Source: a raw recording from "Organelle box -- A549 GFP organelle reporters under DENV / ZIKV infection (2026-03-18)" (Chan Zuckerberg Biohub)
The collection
Live A549 human lung adenocarcinoma cells, each well carrying one GFP-tagged organelle marker, were imaged in 3D every 6 h on a spinning-disk confocal. Conditions were Dengue virus, Zika virus and two uninfected wells, so that organelles can be compared with and without infection. For this marker there are 9 Zika fields (well D4), 9 Dengue fields (C4) and 17 uninfected fields (A4, B4).

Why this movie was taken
It is one routine field of the Zika well, not chosen for what it shows, and may be uneventful. Left: GFP-ATG101, a marker for autophagosome formation sites, as a maximum projection that may not span the whole cell depth (gamma 0.7, fixed contrast; brightest parts can saturate). Right: label-free phase, one plane. Four frames, at 0, 6, 12 and 18 h after the first; filming began a few hours after virus was added, dose not given. 0.353 µm per pixel. No channel shows which cells are infected. Cells can move, divide or detach unseen between frames; bleaching, drift and focus are uncorrected. Fields of one well may overlap and are not independent replicates.

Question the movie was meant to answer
In a Zika-exposed well, do the GFP-ATG101 signal and the cells' number, shape or phase appearance change over 18 h, and if so how?

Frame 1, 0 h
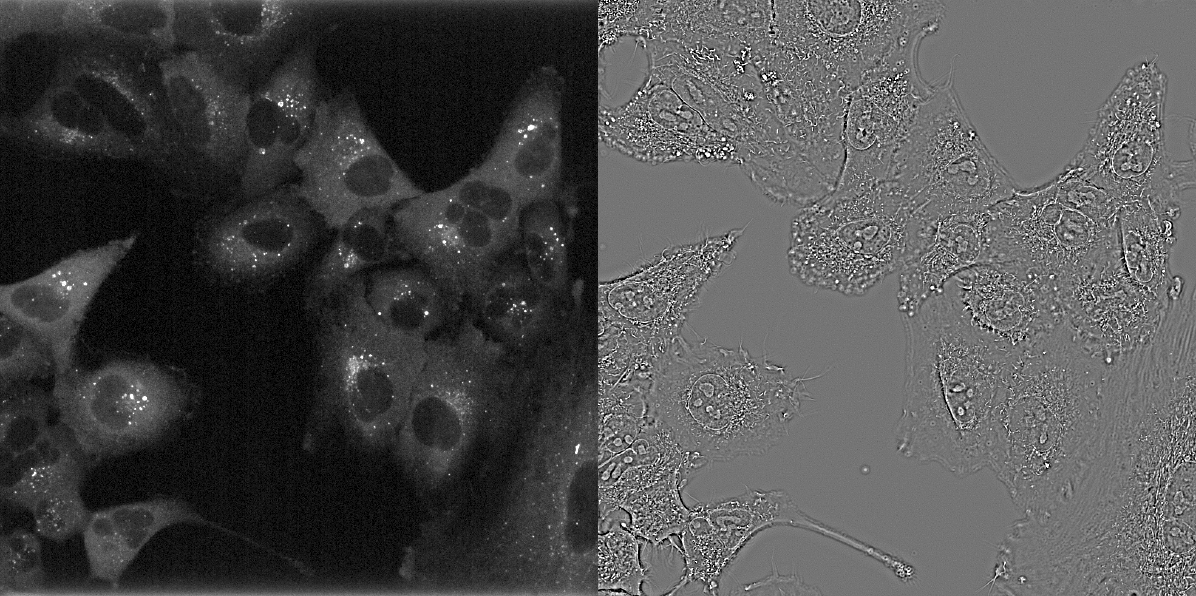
These A549 lung epithelial cells carry GFP-tagged ATG101, a subunit of the ULK1 complex that starts autophagy. From other work, ATG101 binds and stabilises ATG13. With ULK1 and FIP200, they stay mostly dispersed in the cytosol while mTORC1 is active, then gather on the ER when nutrients fall or stress rises, seeding short-lived autophagosome formation sites. Zika virus replicates on remodelled ER, and in other cells its NS4A and NS4B proteins dampen Akt–mTOR signalling and induce autophagy. The experiment therefore asks whether infection shifts ATG101 between cytosol and puncta, and whether the cells suffer.

At this point most of the tagged ATG101 is a diffuse cytosolic pool, largely excluded from nuclei, with puncta in nearly every cell. Many puncta cluster beside the nucleus, and the largest, about a micrometre or more across, may be aggregates or lysosomal accumulations rather than active formation sites. Reporter level and puncta number vary between neighbours, and a few cells appear binucleate.

The cells look healthy: flat, adherent islands with clear nucleoli, retraction fibres, one long trailing process and fibrous bundles, probably stress fibres, in a very large cell. Puncta this early cannot be assigned to Zika, since infected cells are unmarked and basal autophagy could produce them.

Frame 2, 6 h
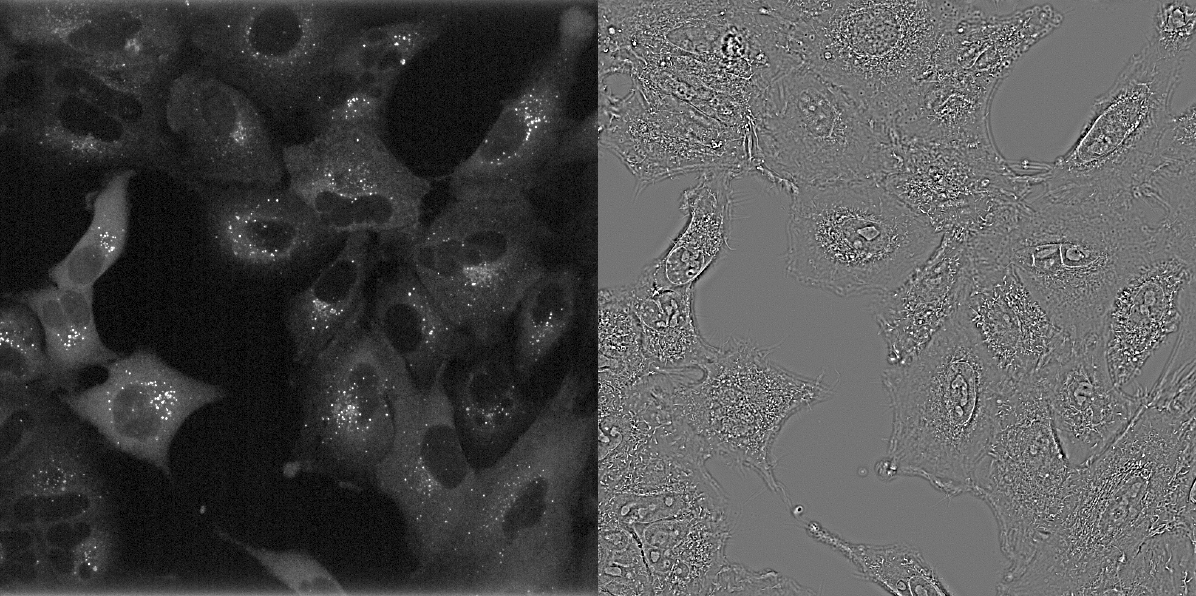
The cells keep a large dispersed ATG101 reserve while continuing to gather part of it beside the nucleus, and the balance has barely shifted. Puncta stay at about 32 to 33 per 1,000 µm² of cell area, so the slightly larger total mostly follows the larger area the cells now cover. Individual cells do vary: in one central cell a hazy juxtanuclear patch now reads as a swarm of discrete dots, while a neighbour seems to have lost its two largest spots. The dots look crisper overall, but the same sharpening occurs in uninfected wells over these hours, so it probably reflects focus rather than a change in the structures. ULK1-complex formation sites usually last minutes, so many dots are probably newly assembled. Clustering near the nucleus could equally reflect lysosomes or aggregates collecting near the microtubule-organising centre. Nothing here yet suggests a Zika-induced rise.

The cells remain motile and well spread. The islands have rearranged, and the long-tailed cell appears to have crawled along its process, though six hours leaves its identity uncertain. I see no widespread rounding, vacuolation or clear loss; one compact granular clump in the upper-left island may be a dying cell or debris. Multilobed or multiple nuclei were present from the start, so infection need not explain them.

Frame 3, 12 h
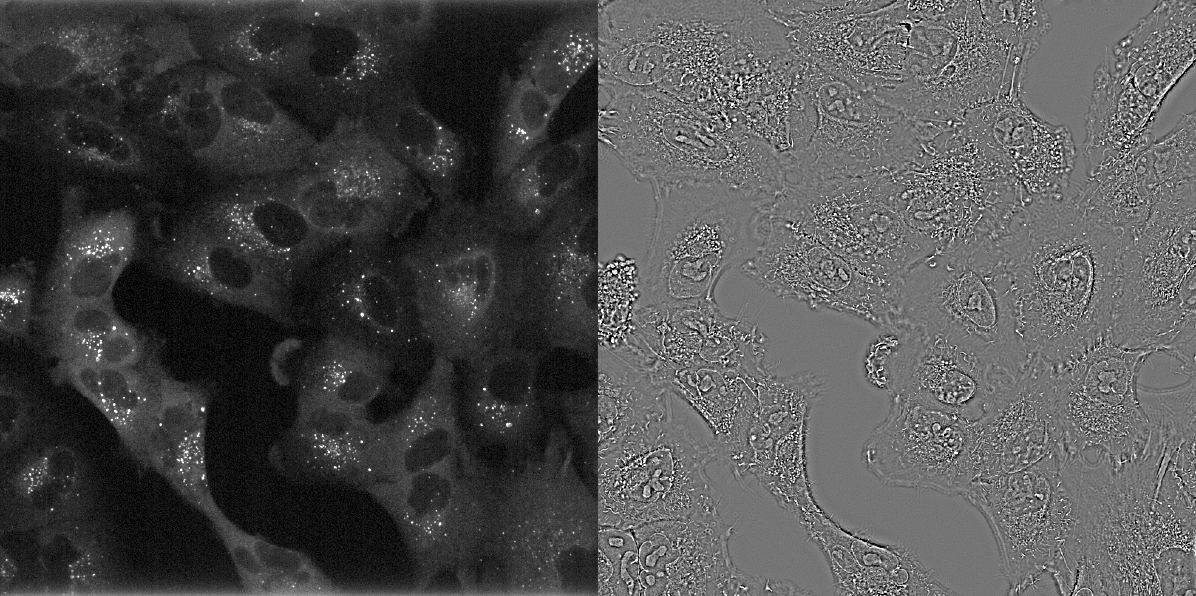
The cells still hold a large dispersed ATG101 pool, but more of it is now concentrated beside the nucleus. Puncta have become brighter as well as modestly denser, from about 32 to 36 per 1,000 µm² of cell area, and several clusters in the bright-reporter chain at the left look fuller than at 6 h. Sustained ULK1-complex assembly would produce this, as would slower clearance or lysosomal accumulation. Higher reporter expression could also help, though dim cells have clusters too. Zika replicating on the ER could be driving it, but nutrient depletion fits equally well. One right-centre cell shows a hazy patch, much like the one in the multinucleate cell there at 6 h, and now a faint rim around its nucleus. This could be ATG101 near perinuclear ER, or simply thicker cytoplasm around a raised nucleus.

Some cells have probably divided since 6 h. Below the gap, where a single large nucleus lay, two smaller nuclei now face each other across a straight boundary, with puncta clusters on opposite outer sides, as expected of daughters; the neighbour to their left has become a similar pair. The bright chain has extended and now touches the elongated cell below, by crawling and perhaps another division. Most cells stay flat with clear nucleoli. A compact, granular, punctate cell at the left edge is probably contracting. The granular crescent in the gap borders a thin lamella and is probably that cell's ruffled, thickened edge. Neither establishes a virus effect.

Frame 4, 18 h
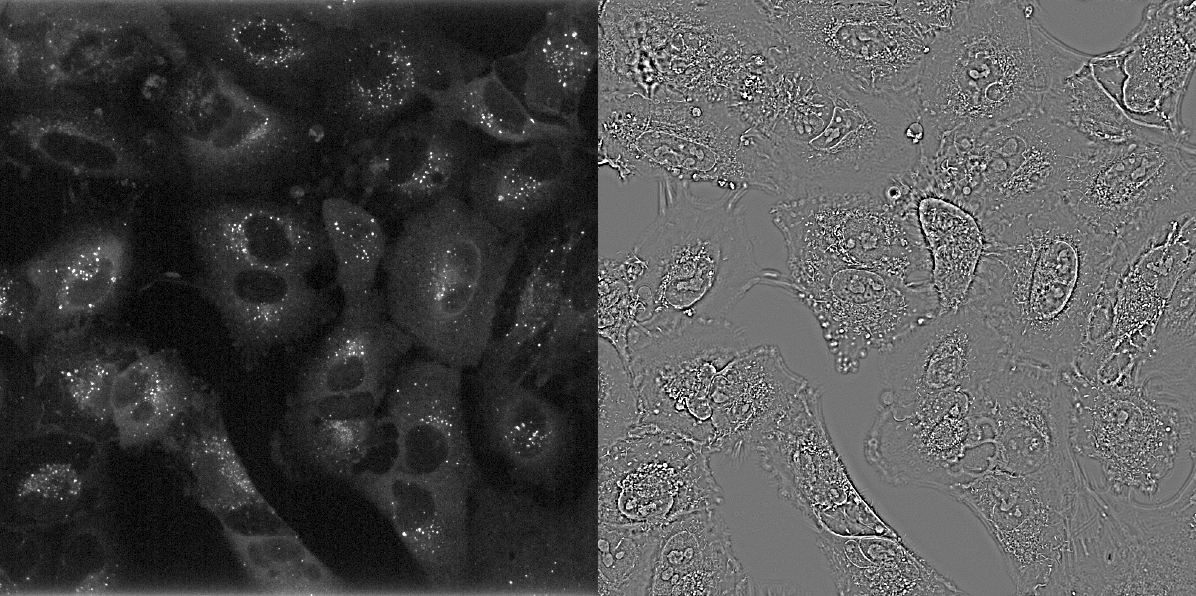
The cells have not built further on the 12 h rise in ATG101 puncta, which stay near 37 per 1,000 µm² of cell area with the same share of signal. They keep a dispersed pool and juxtanuclear clusters, but redistribute them unevenly. In the upper of the paired nuclei above the gap, dots now line much of the nuclear edge. A lower neighbour's discrete cluster has become a hazy patch, and the lower bright-chain cell appears to carry finer dots. Assembly and disassembly probably roughly balance, although focus could blur a cluster and bleaching could dim the diffuse pool. The right-centre cell keeps its hazy patch and faint nuclear rim, so that arrangement can apparently persist for hours.

What changes most is the cells' relief in phase. Several now have sharp, raised edges: a compact central cell, a folded pair at the upper right, a narrow cell at the right edge and the lower bright-chain cell. The upper-left island is coarsely granular, and the strongly contrasting part of the field has doubled, from about 2% to 4%. These cells are probably contracting or thickening, although crowding or a focus shift could contribute. Small round bodies near the central cell may be shed blebs. The bright chain has loosened as its cells crawled apart, and the crescent in the gap is gone, probably because the lamella stopped ruffling. Most cells remain flat and attached, so there is no widespread cytopathic effect, and neither the puncta nor the contracted cells can be assigned to Zika without infection labelling.

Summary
ATG101, a ULK1-complex subunit, cycles between a dispersed cytosolic pool and puncta where autophagosomes may start. From other work, starvation or stress favours assembly, and completed sites normally come apart within minutes. Puncta seen six hours apart are therefore probably different structures, unless they are aggregates or lysosomal deposits.

At 0 h nearly every cell already had puncta, some large and beside the nucleus, within a mainly diffuse pool. Puncta density hardly changed by 6 h. By 12 h puncta were brighter and modestly denser, with fuller juxtanuclear clusters, and by 18 h there was no further rise. More assembly or slower clearance could explain the increase.

Meanwhile the cells crawled, spread and probably divided: by 12 h two single nuclei near the gap had become facing pairs. A bright-reporter chain lengthened, touched an elongated cell, then loosened. Most cells remained flat and attached, but at 18 h several had sharp, raised edges, as if contracting or thickening.

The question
The movie answers this partly. ATG101: puncta run at about 33, 32, 36 and 37 per 1,000 µm² of cell area at 0, 6, 12 and 18 h, and their share of the signal rises from about 3% to 5%, mostly between 6 and 12 h. In three uninfected fields density fell from 36–39 to 21–26 over 18 h and the share slipped slightly. Two other fields of the Zika well disagree, one rising in share and one ending flat, so the well shows no consistent increase. Number: roughly two dozen cells by eye become a little over thirty, through movement and probable divisions, with no large loss. Shape and phase: cells cover more of the field, and strong phase contrast doubles between 12 and 18 h (2% to 4%) as several cells contract or thicken, without widespread rounding or vacuolation. The other two Zika fields show the same late rise (1.4% to 3.1% and 1.6% to 4.8%), while the three uninfected fields end near 1.9%. This fits an early virus effect, but these fields share one well, so focus or well condition could also produce it. In A549 cells Zika's effect on impedance was most pronounced about three days after infection (PMC9431523), so mild damage this early would not be surprising. Infected cells are unmarked, and Zika cannot be shown to be the cause.

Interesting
1. The right-centre cell shows a hazy ATG101 patch and faint nuclear rim at 12 and 18 h. ATG101 may be held near perinuclear ER, perhaps at viral replication sites, but a similar rim appears in an uninfected cell and in a Zika-well cell at 0 h, so thicker cytoplasm or a raised nucleus is more likely. Confidence in a viral cause is very low. Single z-slices with ER and Zika NS3 or double-stranded RNA staining would test it.

2. Puncta grow brighter from 6 to 12 h, and the largest spots do not give way to finer ones. ATG13 structures in starved cells measured no more than 300 nm (PMC4987534), so spots of a micrometre or more are probably clusters, aggregates or lysosomal deposits. Confidence is moderate in the pattern, low in the cause. Minute-scale imaging with FIP200, WIPI2 and LAMP1, with and without a ULK1 inhibitor, would separate these.

3. Several cells acquire sharp, raised edges at 18 h, as do cells in other fields of this well. Infection may be making them contract before they detach, or the well may simply differ. Confidence is moderate in the change, low in the cause. Replicate wells with an infection reporter and phase z-stacks would decide.

